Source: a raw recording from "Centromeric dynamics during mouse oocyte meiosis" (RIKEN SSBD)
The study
The dataset holds confocal time-lapses of mouse oocytes in meiosis, on SUMO, the PIAS SUMO ligases, Sgo2 and PP2A at centromeres, and on centromeric cohesion.

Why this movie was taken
It is one of several recordings of oocytes expressing mEGFP-PIAS1(dn), the dominant-negative C350S form of the ligase; others express mEGFP-PIAS1 without that change. It was not chosen for what it shows and may be uneventful. Left panel: fluorescence, a maximum projection of 10 planes 2.7 µm apart, so depth is lost; green is the fusion, magenta is H2B-mCherry (chromosomes). Right panel: transmitted light, middle plane only. The field is 30 µm, 0.094 µm per pixel. There are 105 frames about 9.46 min apart, from 0 to 983.3 min; 13 are missing and black. The stage at the first frame is not recorded, and no treatment time is given. Jumps of the whole field are probably the microscope re-centring. Images are smoothed, gamma 0.8, with one fixed contrast per channel, so a weak channel can show mostly background; bleaching is uncorrected.

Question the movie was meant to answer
Not stated; probably, where is the mutant PIAS1 fusion over time, and how do the chromosomes behave in an oocyte expressing it?

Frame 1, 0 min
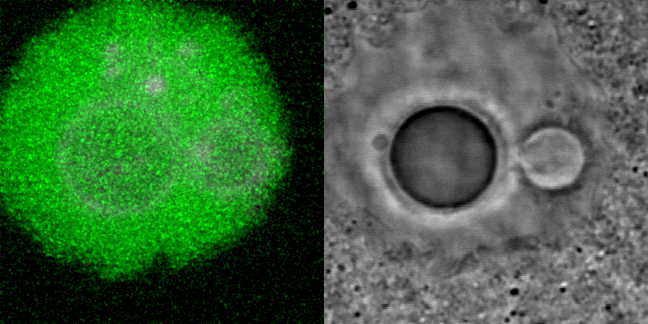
This is a fully formed mouse oocyte nucleus, the germinal vesicle, still intact and so in prophase I, either still arrested or only just released. Transmitted light shows smooth nucleoplasm bordered by granular cytoplasm, with a large nucleolus about 10 µm across and a smaller one beside it. H2B-mCherry forms faint rims around both nucleoli and a few brighter clumps elsewhere, probably chromocentres. Chromatin wrapped around the nucleolus is typical of oocytes nearing meiotic competence, but the weak signal does not allow firm staging.

The mEGFP-PIAS1(dn) fusion fills the nucleoplasm, stops sharply at the nuclear edge and is nearly absent from cytoplasm, so it is imported and retained. It is dimmer over the nucleoli, which suggests exclusion; the projection adds nucleoplasm above and below them, so the true contrast is probably greater. It does not follow the chromatin, and no centromere-like foci stand out.

In other work, falling cAMP and rising CDK1 activity break down this envelope; chromosomes then condense, a spindle assembles, and separase cuts arm cohesin while Sgo2–PP2A protects centromeric cohesin (PMC12436617). PIAS ligases promote SUMO transfer, and C350S should disable that activity. The recording can test where the mutant goes once the nucleus opens, and whether the chromosomes behave normally, though a wild-type comparison is needed to assign any defect to it.

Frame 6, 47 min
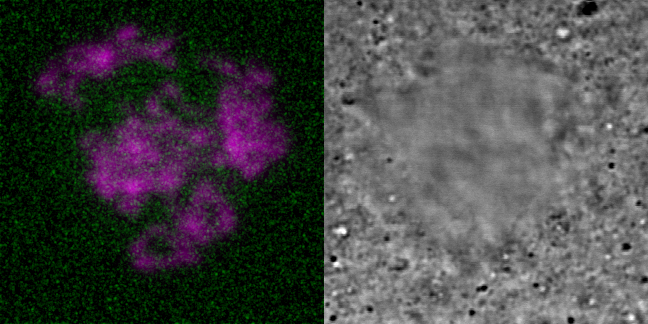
The oocyte has resumed meiosis: between 38 and 47 min its nuclear envelope broke down. Until then the nucleus rotated and changed outline but held the fusion, so its barrier still worked. By 47 min both nucleoli are gone, and the remaining smooth zone merges with granular cytoplasm without a sharp border. The oocyte was therefore meiotically competent.

The mEGFP-PIAS1(dn) signal loses most of its brightness in this one step, but is not yet even: a faint residue over the former nuclear area is still up to about twice the surrounding level, so the contents are probably still mixing out. Spreading from the nucleus through an oocyte perhaps twenty times larger in volume could explain the loss without degradation. No clear enrichment on chromatin remains, so most of the mutant was probably soluble.

H2B-mCherry now marks brighter, irregular chromatin masses scattered across the former nuclear area, consistent with condensation. Cytoplasmic H2B reaching chromatin may add to the rise, but I can't separate the two. Individual bivalents are not resolved.

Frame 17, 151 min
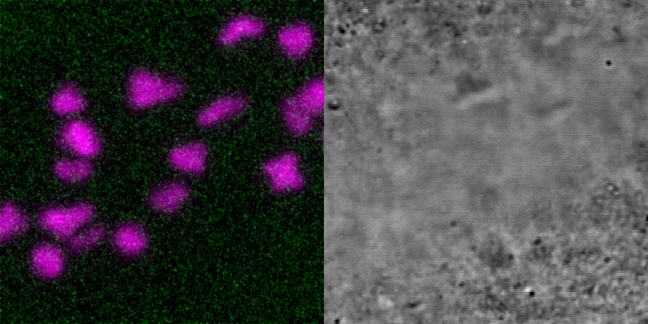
The oocyte has moved into early prometaphase I: its chromatin has condensed into compact, separate bodies, most of them probably bivalents. H2B-mCherry marks thick joined strands by 66 min, clumps of short bodies by 85–95 min, and mostly individual bodies by 113 min. About 16 are now in view, compatible with the mouse's 20 bivalents because some overlap or leave the field. Rod and cross shapes suggest homologues still joined by chiasmata.

The bodies then spread across and past the field without forming a plate. Microtubules from acentriolar organising centres probably push them outward, as in other mouse oocytes, but none are labelled here. A growing organelle-poor zone fits a microtubule mass excluding granules. Its thin border at 76–95 min could be residual envelope or ER membrane; the fusion had already evened out through the cytoplasm by 57 min, so the nuclear barrier had failed before this border appears.

mEGFP-PIAS1(dn) remains near background, with no centromeric foci, so any bound pool is below detection. Condensation and individualisation proceeded with the mutant present, though its activity is not measured.

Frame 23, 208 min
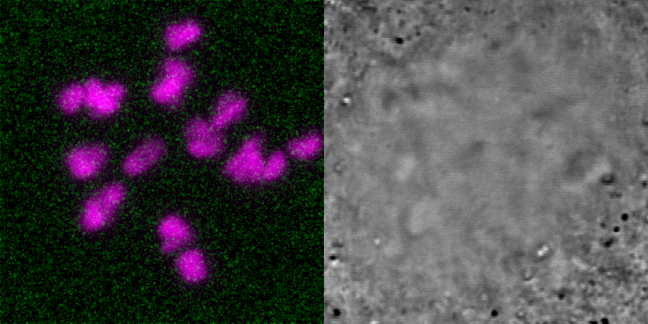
The oocyte is still in prometaphase I: its bivalents have not formed a plate about 160–170 min after envelope breakdown, but the scattered set is now drawing together. In other mouse oocytes, chromosomes are still scattered through the spindle at about 4 h and align only by about 8 h (PMC4418673), so this alone does not indicate a defect.

The chromosomes' mean spread about their centre falls from about 10.6 µm at 161 min to 9.8 µm at 180 min and 8.4 µm at 199 min, then holds at 208 min. Individual bivalents still change places within this slow gathering, and neighbours meet and separate within one or two frames, probably through motor forces and unstable kinetochore attachments. Several elongated bivalents share a similar tilt from 180 min onward, possibly along an emerging spindle axis; kinetochores and microtubules are unlabelled, so this is a guess. The organelle-poor zone remains broad, consistent with a large spindle region.

H2B-mCherry shows no clear separation of homologues, as expected while arm cohesin holds chiasmata. mEGFP-PIAS1(dn) remains near background without centromeric foci; scattered specks over chromosomes resemble the surrounding noise.

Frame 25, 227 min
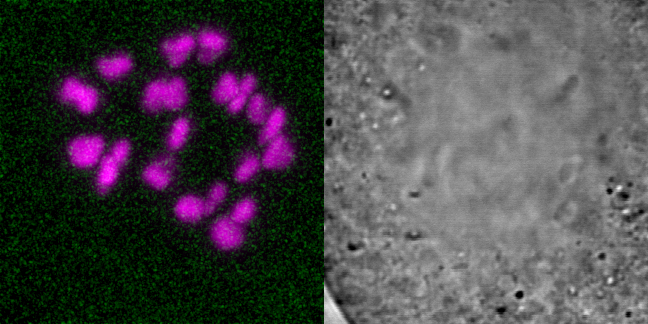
The oocyte remains in prometaphase I, but its bivalents now sit mostly around a broad, irregular ring about 20 µm across, with a few still inside it. The ring is suggested at 217 min and clearer at 227 min. I count about 19 bodies, so nearly all 20 bivalents are probably in view, still compact and with no clear separation of homologues.

In other mouse oocytes, bivalents form a "prometaphase belt" around the early spindle before biorientation. This could be that belt viewed roughly end-on, or bivalents on the surface of a rounded microtubule mass; lost depth and unlabelled microtubules leave both open. The organelle-poor zone around them fits either.

The oocyte's edge has entered one corner, about 20 µm from the group's centre. This could be spindle displacement or microscope re-centring, so I don't call it migration.

mEGFP-PIAS1(dn) still shows no convincing centromeric foci.

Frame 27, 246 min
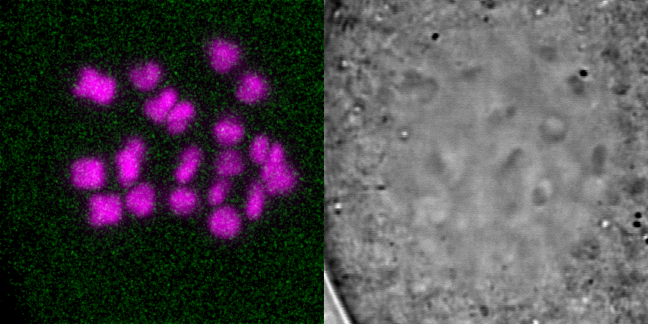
The oocyte is still in prometaphase I, about 200 min after envelope breakdown, and its bivalents have not held the ring arrangement. They regroup by 236 min, and by 246 min several occupy the former gap. The 227 min ring was therefore either a short-lived belt or a passing projection of bivalents around a three-dimensional spindle. About 19–20 bodies remain in view, with no clear homologue separation. The group is slightly smaller, about 21 by 19 µm against 22 by 21 µm at 227 min, so bivalents are changing places within a slow gathering rather than congressing to a plate. Unstable kinetochore attachments and motor forces probably drive the exchanges. One inner bivalent keeps its tilt throughout while its neighbours change places, perhaps because it is already under directed tension, but this is a guess.

The faint mEGFP-channel haze now drops away outside the oocyte's edge. Some of it therefore comes from the cytoplasm, as diluted fusion or autofluorescence, which fits the earlier dispersal idea. No centromeric foci stand out.

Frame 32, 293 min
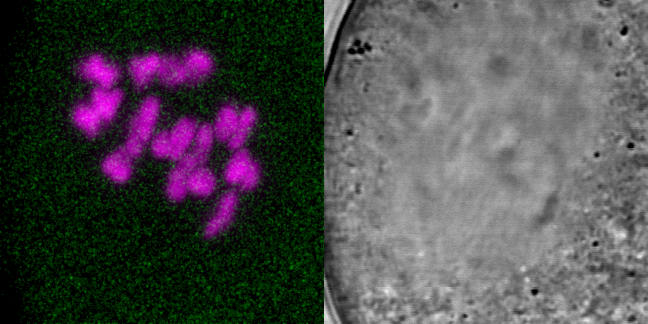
The oocyte is still in prometaphase I about 250 min after envelope breakdown, and its bivalents keep gathering and may now be starting to biorient. The group shrinks from about 23 by 17 µm at 274 min to 20 by 15 µm at 293 min. Several bivalents look elongated with the same tilt at 274 and 293 min, as kinetochores pulled toward opposite poles would produce while chiasmata hold. Their long axes run roughly across the oblique band the group now forms, which strengthens the earlier spindle-axis guess. Overlap hides individual bivalents, so the longest body could be two in line.

The group's centre also lies nearer the oocyte's edge, about 16–17 µm away rather than 20. Re-centring within the plane would not change that distance, but oocyte rolling or a focus change could, so cortical migration is not established.

There is no clear homologue separation, and mEGFP-PIAS1(dn) remains near background without foci.

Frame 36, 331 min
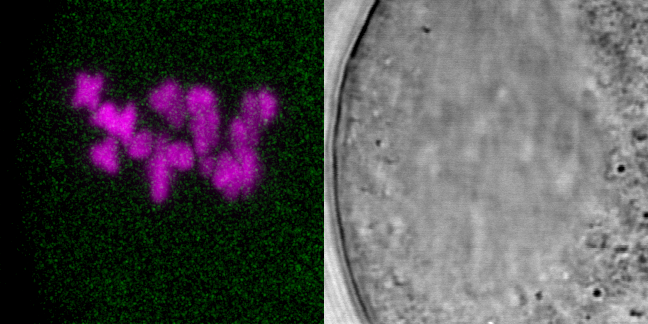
The oocyte is now in late prometaphase I, about 285 min after envelope breakdown, and its bivalents are probably congressing. The group narrows from about 15 to 12 µm across while staying 19–20 µm long. This is still a loose band rather than a metaphase plate.

At 312 and 321 min, many elongated bivalents lie nearly parallel across this band, one about 7 µm long. That supports biorientation along a shared spindle axis, with chiasmata resisting the pull. By 331 min overlap makes the order less clear, so some attachments may still be changing. No homologues clearly separate.

The bivalents' common tilt turns as a granule cluster slides along the cortex in the same sense until 321 min, so the whole oocyte probably rotated. The group's centre edges from about 16.5 to 15.5 µm from the oocyte's border, a small approach that rolling or focus could also produce. mEGFP-PIAS1(dn) still shows no convincing foci.

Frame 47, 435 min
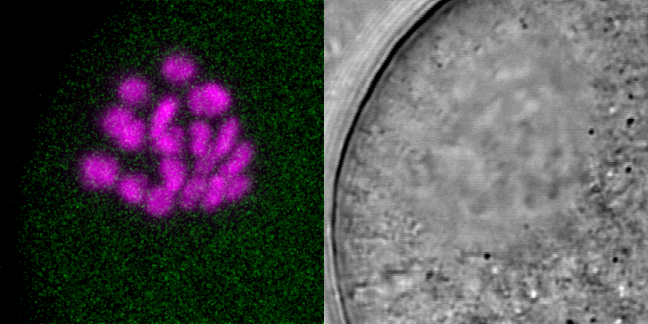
The oocyte's bivalents probably biorient more fully through 378 min, and then its spindle seems to tip toward the viewing axis. From 350 to 378 min, many become slim rods lying parallel across a band about 18 µm long, as homologues pulled toward opposite poles but held by chiasmata would. Faint streaks in the organelle-poor zone with the same tilt at 397 min may be spindle fibres. The rods remain staggered rather than in a tight plate.

By 435 min the band is a rosette about 16 µm across, and many bodies look short and round. The organelle-poor zone has also shrunk to a rounder patch, as an elongated spindle seen nearly end-on would look. Loss of tension and alignment could round and scatter bivalents too, but would not readily explain the smaller zone.

The group's centre has moved steadily closer to the oocyte's edge, from about 15.5 µm at 331 min to 14.4 µm at 378 min and 13 µm now. That fits the spindle approaching the cortex, though rotation makes migration uncertain. No homologues clearly separate about 390 min after envelope breakdown, and mEGFP-PIAS1(dn) still shows no convincing foci.

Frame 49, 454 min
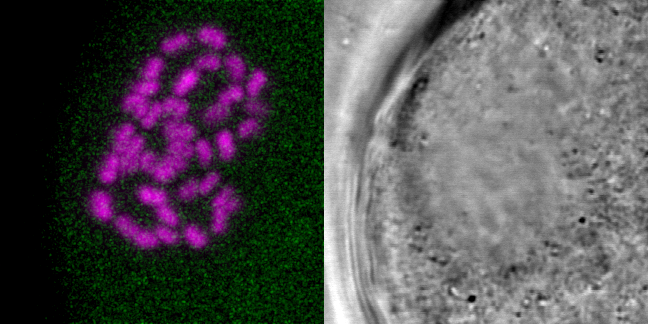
The oocyte enters anaphase I between 444 and 454 min, about 400 min after envelope breakdown. At 444 min its bivalents are still joined, mostly as compact bodies in an open rosette, consistent with a plate seen nearly end-on. This weakens the idea that lost tension scattered them at 435 min.

By 454 min about 35–40 smaller bodies form two overlapping ring-like groups, and the chromosomes span about 21 µm instead of 16. Such near doubling fits 20 bivalents splitting into 40 dyads. Probably APC/C has triggered securin and cyclin B1 destruction, freeing separase to cut arm cohesin. The count argues against wholesale sister separation, so centromeric cohesion probably survives, but overlap could hide single chromatids or laggards.

The nearby cortex looks uneven and granular, perhaps early polar-body shaping or simply oocyte movement. mEGFP-PIAS1(dn) shows no convincing foci; its expression did not prevent anaphase onset here.

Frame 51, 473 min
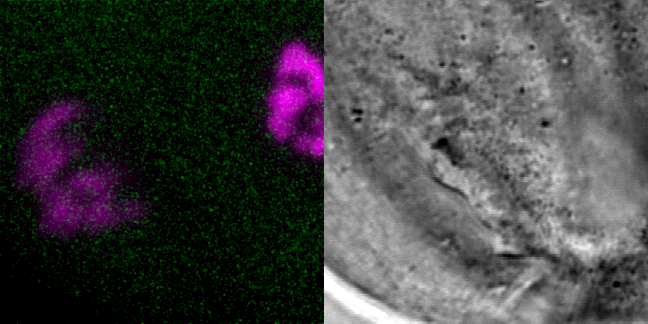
The oocyte has completed most of homologue segregation and is in late anaphase or telophase I. In one 19-min step, its two overlapping dyad groups become two compact masses with centres at least 23 µm apart, up from about 11 µm. The spindle poles probably moved apart as the central spindle lengthened, though rotation of a tilted spindle could exaggerate the change.

Each mass keeps a ring-like outline, but its dyads are packed too tightly to check a 20:20 split. No H2B-mCherry bridge or laggard lies between them, which eases my earlier concern about hidden laggards; faint or out-of-plane ones could be missed.

The outer mass lies beside a new membrane-like boundary under the zona, while the other lies in an organelle-poor zone farther inward. The outer one is probably the polar-body set, but completed cytokinesis is not shown. Its dim blur probably reflects depth.

mEGFP-PIAS1(dn) remains diffuse. Mouse oocytes normally enter meiosis II without an intervening interphase (PMC4418673), so no nuclear re-accumulation is expected.

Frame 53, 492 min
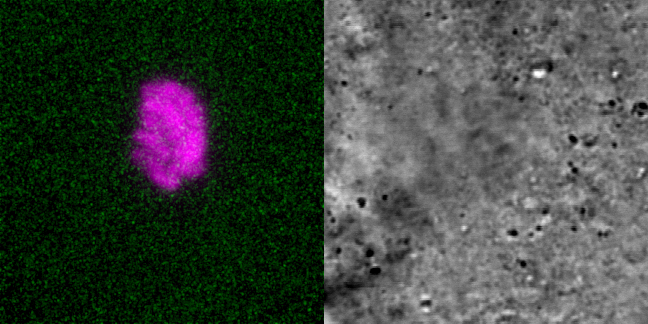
The oocyte is probably in telophase I, with its retained dyads packing into one chromatin mass before meiosis II. Dark gaps and separate lobes were clear in this set at 473 min. They have mostly filled by 482 min, and by 492 min the H2B-mCherry outline is a smoother oval, about 10.7 by 7.2 µm. Its size hardly changes between 482 and 492 min, and transmitted light shows no nuclear border or nucleoli, so nothing suggests a nucleus re-forming. In other mouse oocytes, cyclin B1 resynthesis and Mos–MAPK activity keep chromatin condensed between divisions. Some gap-filling could come from the ring tilting under projection.

The organelle-poor zone around the mass probably holds the remaining spindle microtubules. The field has re-centred on this set, leaving the outer one out of view, so polar-body completion can't be followed.

mEGFP-PIAS1(dn) is no brighter over chromatin than beside it, so the mutant shows no binding as the chromosomes pack together. No centromeric foci stand out.

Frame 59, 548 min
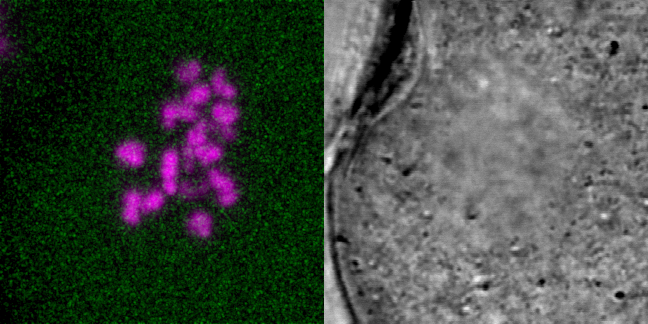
The oocyte has entered prometaphase II directly, without visibly forming a nucleus: its retained chromatin mass resolves into separate chromosomes. Gaps reopen from 501 min, lobes project by 520–529 min, and distinct bodies spread out by 539–548 min, about 95 min after anaphase I was first seen. The set grows from about 11 by 7 µm to about 17 by 12 µm. Rising CDK1 activity probably loosens chromosome clustering while a new spindle's microtubules push the bodies apart. The broad, rounded organelle-poor zone fits that spindle, though microtubules are unlabelled.

I count about 16–18 bodies, some rod-like or two-lobed. This fits 20 partly overlapping dyads better than 40 single chromatids, so centromeric cohesion probably survived anaphase I with the mutant present. A few prematurely separated sisters could go unnoticed.

A distinct membrane now borders the oocyte, with faint H2B-mCherry beyond it, probably polar-body chromatin. This supports extrusion without proving completed abscission. The mEGFP-channel haze has crept up in the cytoplasm through these frames, as continued translation of the fusion would do, yet chromosomes stay no brighter than their surroundings.

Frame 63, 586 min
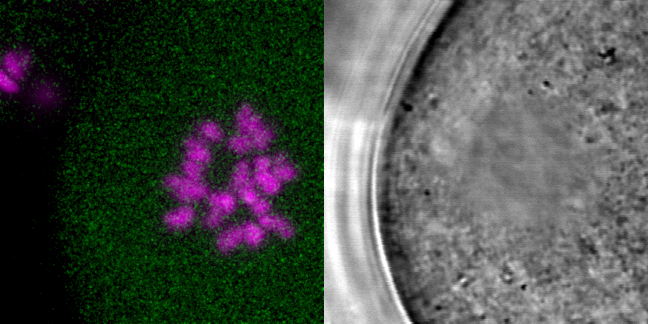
The oocyte remains in prometaphase II, where its dyads first scatter further and then begin to gather, probably as spindle microtubules capture them. The retained set rounds out to about 16 µm in both directions at 558 min, from about 17 by 11 µm, then tightens to about 14 by 12 µm by 586 min. Because the bodies change neighbours throughout and form no plate, this may be early congression or another passing rearrangement. The organelle-poor zone also looks smaller and smoother, consistent with a compacting spindle, although its tilt could contribute.

At 567 min about 20 bodies can be distinguished, many two-lobed, which strengthens the case that sister chromatids remain joined. A few small bodies could be single chromatids or dyads seen end-on.

Several H2B-mCherry clumps now lie outside the oocyte's smooth edge, with faint mEGFP-channel haze around them. This supports a first polar body with its own cytoplasm, though abscission isn't resolved. mEGFP-PIAS1(dn) still shows no convincing foci.

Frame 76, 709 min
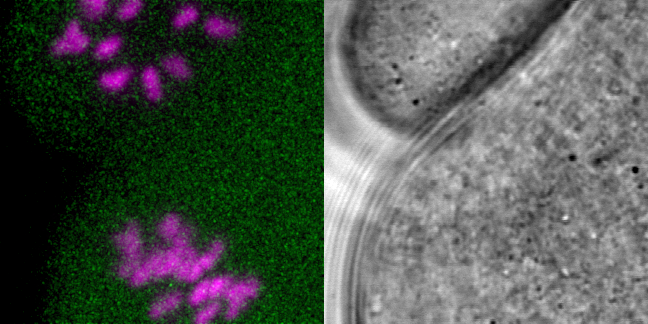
The oocyte is still in prometaphase II or an unsettled metaphase II, about 255 min after anaphase I was seen. At 596 min its dyads form two side-by-side blocks with a gap between them, briefly resembling a division. They are one arc by 605 min, about 13 by 10 µm, so this was a rearrangement or a spindle seen at a new tilt, not anaphase II. The dyads later form a ring-like rosette at 690 min and an irregular band with projecting bodies by 709 min. At 615–671 min few dyads show and the organelle-poor zone is lost from the middle plane; the full set is back at 681 min, so much of it had been out of focus or outside the stack.

The first polar body is now clearly a compartment with its own granular cytoplasm. A continuous boundary, over 15 µm long, separates it from the oocyte, strengthening extrusion though not proving abscission. Its chromosomes are compact, scattered and changing places, with no nucleus visible; probably it still has M-phase activity and perhaps some microtubules. A single body lies between the two sets at 643 and 681 min. It could be a polar-body chromosome at another depth or a stray oocyte dyad.

mEGFP-PIAS1(dn) haze occupies both compartments, dimmer in the polar body, and keeps rising slowly in the oocyte, without convincing foci.

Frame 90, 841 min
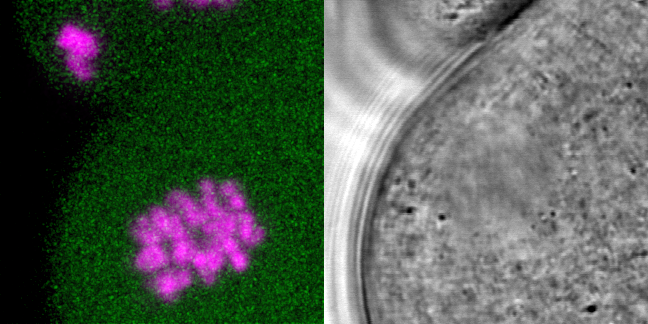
The oocyte has probably reached a metaphase II-like arrangement, with its dyads ordered along a shared spindle axis. They are still staggered at 728 min, but from 766 to 794 min many are parallel rods in a band about 12–13 by 9 µm, pointing toward an organelle-poor zone with faint streaks on the polar-body side. That zone probably holds one half of a tilted spindle. The band is about as thick as the meiosis II plates of other oocytes in this dataset, so it may be a plate seen nearly side-on. It loosens into an uneven fan at 813 min, and by 841 min the dyads form a rosette about 12 by 10 µm with a small gap, which suits a plate tipping toward end-on view; lost order could look similar.

About 18–20 bodies, several two-lobed, remain in one group nearly 390 min after anaphase I was seen. This fits persistent sister cohesion and the normal metaphase II arrest, in which Emi2 restrains APC/C until fertilisation (PMC4602232).

Some polar-body chromosomes gather into one bright clump from 804 min; overlap, clustering or early degeneration could explain it. The mEGFP-PIAS1(dn) haze keeps rising but stays diffuse, without convincing foci.

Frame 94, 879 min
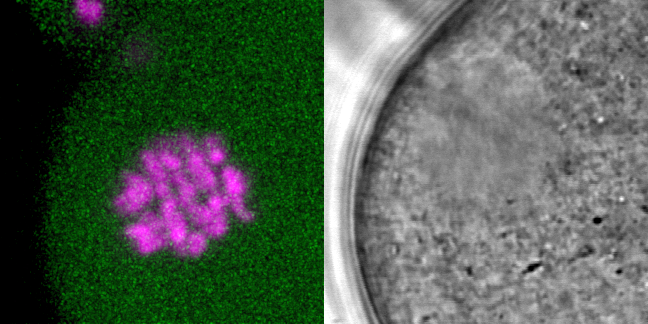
The oocyte still holds its dyads in one group, now broader than the band seen at 794 min. The set is about 13 by 11 µm throughout, so either the plate has tilted toward the viewer or its dyads have lost some alignment. Several parallel rods point toward the polar-body side at 851 and 870 min, then many bodies look shorter and less ordered by 879 min. Dyads may be pulled between opposite poles on a tilted spindle, with changing tilt or attachment altering their appearance. One slim body keeps projecting from the flank, perhaps an incompletely aligned dyad or a single chromatid.

The organelle-poor zone is broad again and extends several micrometres beyond the dyads toward the polar body, supporting the earlier half-spindle idea. No second anaphase is visible about 425 min after the first, which fits Emi2-dependent arrest, although unfinished alignment could also delay it.

Several polar-body H2B-mCherry masses appear at 851 min, so the 841 min clump did not represent complete clustering. mEGFP-PIAS1(dn) remains diffuse, without convincing foci.

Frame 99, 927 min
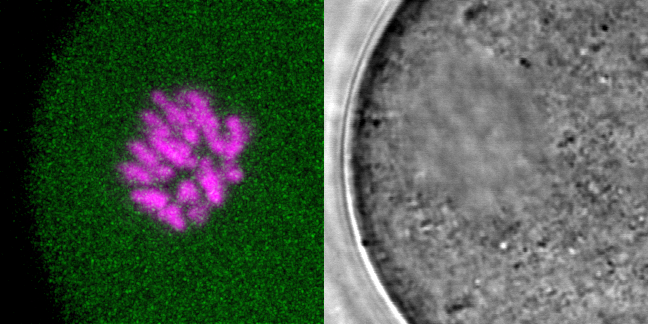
The oocyte's dyads regain a shared orientation but remain staggered, so it is still between prometaphase II and a settled metaphase II. From 889 min slim rods reappear, and by 927 min most lie roughly parallel, pointing to where the polar body was last seen. The disorder at 879 min was therefore probably a passing change of tilt or attachment. Sister kinetochores pulled toward opposite poles would align dyads this way, but the rods still lie several deep in a group about 13 by 12 µm, much as before. A tilted plate could look thicker than it is.

About 18–20 bodies remain together, with no anaphase II about 470 min after anaphase I, which fits intact sister cohesion and Emi2-dependent arrest. The projecting flank body keeps its place through 917 min and looks short and rounded by 927 min; perhaps it is a dyad changing tilt, though a single chromatid remains possible.

The organelle-poor zone still surrounds the dyads and extends along the rod axis. mEGFP-PIAS1(dn) stays diffuse, without convincing foci.

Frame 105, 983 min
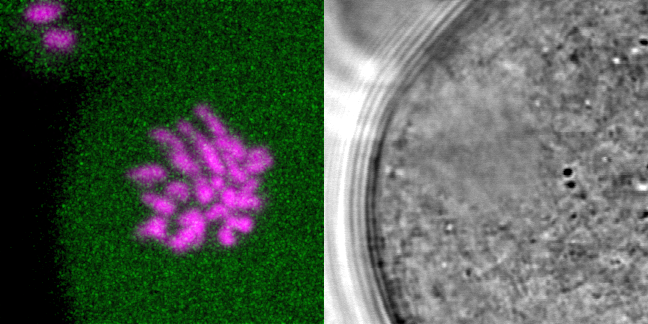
The recording ends with the oocyte's dyads still together but splayed, in prometaphase II, an unsettled metaphase II or a plate seen at an angle. They remain mostly parallel through 945 min, then fan out from about 964 min. At 983 min slim rods splay toward the polar-body side, while bodies on the far side look short and round. The group spans about 13–14 µm, slightly more than before. Changing spindle tilt or unstable sister-kinetochore attachments could explain this; lost depth leaves both open. One body stands slightly apart on the cortical flank, and could be an unaligned dyad or a single chromatid.

With about 20 bodies and no anaphase II some 530 min after anaphase I, sister cohesion probably persists.

Two compact polar-body chromatin masses return to view where the rods point, supporting the earlier spindle-axis reading. Their brightening from 955 min probably reflects rotation or re-centring.

mEGFP-PIAS1(dn) stays diffuse, without convincing foci, and its haze has stopped rising. This oocyte completed homologue segregation despite expressing it, and the loose final view of its dyads cannot by itself be read as an effect of the mutant.

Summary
The mouse oocyte stores its genome in a prophase I nucleus, then divides twice without re-forming a nucleus, using CDK1 activity, spindle forces and stepwise cohesin cleavage (known from other work). Here the nucleus stayed intact until its envelope broke down between 38 and 47 min. Chromatin condensed into bodies, probably bivalents, separate by about 113 min. They scattered until about 151 min, then gathered gradually from 161 to about 331 min while still changing places, and lay as parallel rods by 350–378 min, probably bioriented. The set moved from about 17 to 13 µm from the oocyte's edge (265–435 min). Homologues began separating between 444 and 454 min, about 400 min after envelope breakdown, and formed two masses by 473 min. One set was retained; the other entered a first polar body, whose separate compartment is clear by 709 min, though abscission isn't resolved. The retained mass resolved into individual dyads by 539–548 min with no visible nucleus in between. They split briefly into two blocks at 596 min without dividing, formed a plate-like band at 766–794 min, then a broader set that was splayed at 983 min, with no anaphase II.

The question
The movie answers this partly. mEGFP-PIAS1(dn) fills the nucleoplasm, is dimmer over nucleoli (0 min), and disperses at envelope breakdown (47–57 min). Afterwards it is diffuse, in the oocyte and later the polar body, without convincing chromosomal or centromeric foci (246, 454, 709, 983 min). Two other mutant oocytes look the same. Three oocytes expressing mEGFP-PIAS1 without the mutation differ: their fusion follows chromatin in the nucleus and forms bright chromosomal foci around anaphase I and into meiosis II. Losing the active site therefore probably costs PIAS1 its stable chromosome binding, though a small bound pool could hide under the mutant's strong soluble signal. Chromosomes condense, individualise and segregate without a visible bridge or laggard (454–473 min), then remain in one group of about 20 bodies, which suggests intact sister cohesion. Overlap prevents exact counts. SUMOylation is not measured and there is no oocyte without a fusion, so no effect on chromosome behaviour can be firmly assigned to the mutant.

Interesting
1. Anaphase I comes about 405 min after envelope breakdown here and about 425–450 min in two other mutant oocytes, but roughly 520–590 min in the three expressing PIAS1 without the mutation, two of which drag chromosomes between the separating sets. Excess active ligase may delay and disturb division, or the mutant may hasten it. The difference is clear in these six; its cause is not. H2B-only oocytes, matched expression levels and a checkpoint or securin reporter would test it.

2. The mEGFP-channel haze in the cytoplasm rises steadily from about 104 min to about 870 min, then levels off. It rises across changes of focus and in the other recordings too, so continued translation of the fusion is more likely than a shallower imaging position or autofluorescence. Confidence is high that it rises, moderate on why. Uninjected controls and a translation block would help.

3. The dyads look broad and loose late in meiosis II (813–983 min), about 11–13 µm across their narrow side. At 766–794 min they formed a band about 9 µm thick, like the plates of two other mutant oocytes, so spindle tilt may explain much of it; unstable attachments remain possible. A common effect of the mutant is unlikely. Labelled microtubules and kinetochores with 3D plate measurement would decide.

4. Polar-body chromosomes remain compact, without a visible nucleus, for hours (709–983 min), and change places around 709 min. The polar body may keep M-phase activity and spindle remnants; early degeneration could also condense its chromatin. Confidence is moderate. A CDK1 reporter, tubulin label and viability marker would distinguish these.

